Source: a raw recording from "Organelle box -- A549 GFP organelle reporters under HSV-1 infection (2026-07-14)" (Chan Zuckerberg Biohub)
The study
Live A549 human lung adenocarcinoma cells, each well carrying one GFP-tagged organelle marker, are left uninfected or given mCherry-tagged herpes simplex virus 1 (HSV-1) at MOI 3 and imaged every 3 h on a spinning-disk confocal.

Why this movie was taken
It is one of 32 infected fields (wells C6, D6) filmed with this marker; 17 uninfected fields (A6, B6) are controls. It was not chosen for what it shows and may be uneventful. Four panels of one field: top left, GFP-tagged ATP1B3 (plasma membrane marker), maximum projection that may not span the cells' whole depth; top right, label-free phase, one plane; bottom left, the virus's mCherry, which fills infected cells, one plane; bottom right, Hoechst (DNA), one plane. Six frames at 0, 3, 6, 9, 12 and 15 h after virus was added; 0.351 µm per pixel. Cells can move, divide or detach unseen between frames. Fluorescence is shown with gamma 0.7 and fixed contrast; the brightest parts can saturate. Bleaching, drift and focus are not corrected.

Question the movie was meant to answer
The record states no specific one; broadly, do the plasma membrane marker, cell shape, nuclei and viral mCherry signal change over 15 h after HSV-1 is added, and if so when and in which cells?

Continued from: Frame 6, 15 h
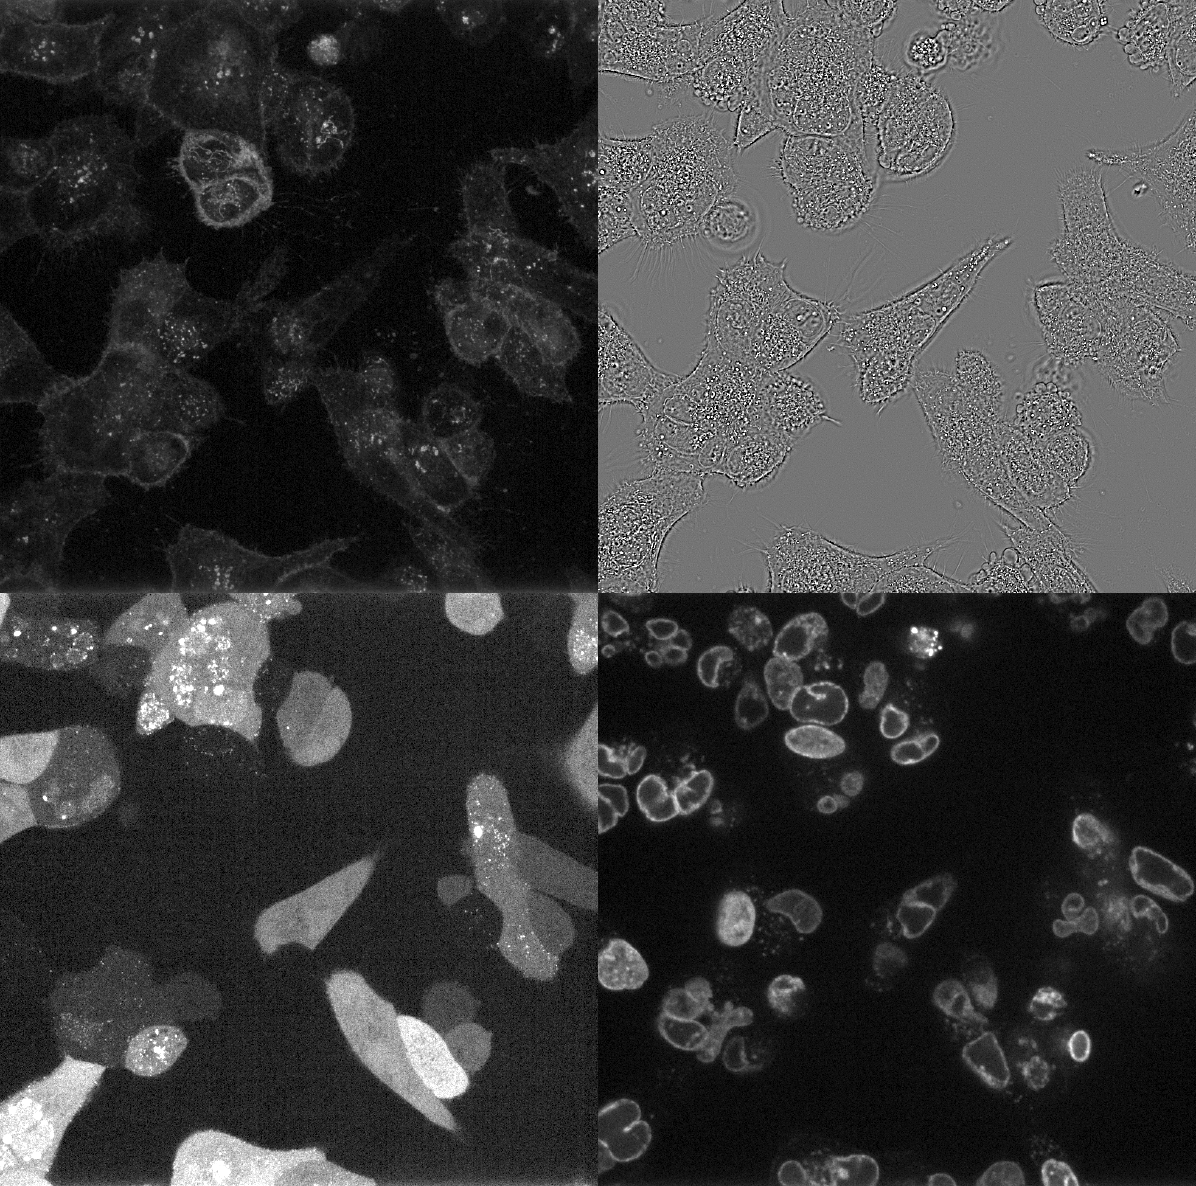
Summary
HSV-1 uses the host nucleus for transcription and genome replication, and the infected cell makes viral protein that mCherry reports. At 0-3 h the A549 cells formed a nearly continuous, motile sheet, with ATP1B3, the Na⁺/K⁺-ATPase β3 subunit, on cell surfaces, borders and intracellular puncta, and no detectable mCherry. At 6 h a few cells showed faint mCherry as gaps opened in the sheet. By 9 h expression was strong in some cells and the sheet had clearly retracted. By 12 h it had broken into islands joined by thin fibres, and more cells were positive. By 15 h about four-fifths of nuclei lay in mCherry-positive cells, at very unequal levels, and granular signal had grown into larger bodies over some nuclei. Many nuclei became pale inside a Hoechst rim, as described when replication compartments push chromatin outward [PMC6832731], although no replication marker was imaged. ATP1B3 dimmed progressively on the cells. Hoechst fragments suggest some death, but the field kept nearly all its nuclei (about 45 throughout), so the gaps come mainly from retraction.

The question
The movie answers this largely when set beside other fields. Viral mCherry is absent at 0 and 3 h, first visible in a few cells at 6 h, strong in some at 9 h, and present in most remaining cells by 15 h. Cell-free area grows from about 7% of the field at 3 h to 12% at 6 h, nearly 30% at 9 h and 40% at 12-15 h. Two other infected fields retract similarly, while three uninfected fields close their gaps, so retraction follows exposure to the virus. It includes cells without detectable mCherry, so it cannot be tied to each cell's expression. Rimmed nuclei rise from 6 h and reach about 70% in mCherry-positive cells at 15 h, against two of nine in negative ones and 3% or fewer in uninfected fields. Rims also appear in mCherry-negative cells from 6 h, probably infection below detection. ATP1B3 falls by about 65-75% by 15 h in infected fields and by about 15-35% in uninfected ones. Bleaching alone is therefore unlikely, but the loss is much the same whether or not a cell shows mCherry, and its mechanism is not shown.

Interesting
First, some contracted cells contain ATP1B3-rich tangles or tubules: a left cell at 12 h, lost by 15 h as mCherry rose, an mCherry-low upper cell at 15 h, and the mCherry-positive crescent-shaped cell at both times. Surface membrane may fold inward during retraction, or endosomes may tubulate; HSV-1 takes its envelope from recycling endocytic membranes [PMC8262985]. I am confident of the structures and that they occur with and without clear mCherry, but not of their origin or any viral role. Z-stacks, an extracellular dye and a recycling-endosome marker would test this.

Second, infected cells differ in mCherry pattern: the upper-left group has granules and bodies over nuclei, while the brightest cell near the former large gap is nearly uniform. This could reflect infection stage, protein aggregation or virus variants. The difference is clear and recurs in another infected well, its meaning uncertain. Capsid and ICP8 staining, plus sequencing of plaque-purified virus, would help.

Third, cells become detectably positive anywhere from 3-6 h to 12-15 h after exposure. In Vero cells, onset varied by more than 3 h even at MOI 5 [PMC5671993]. Unequal genome dose, host state or secondary infection could explain the wider spread here. The spread is clear, its cause unknown. Blocking late spread with neutralising antibody and counting incoming genomes would separate these, though antibody may not stop cell-to-cell transfer.

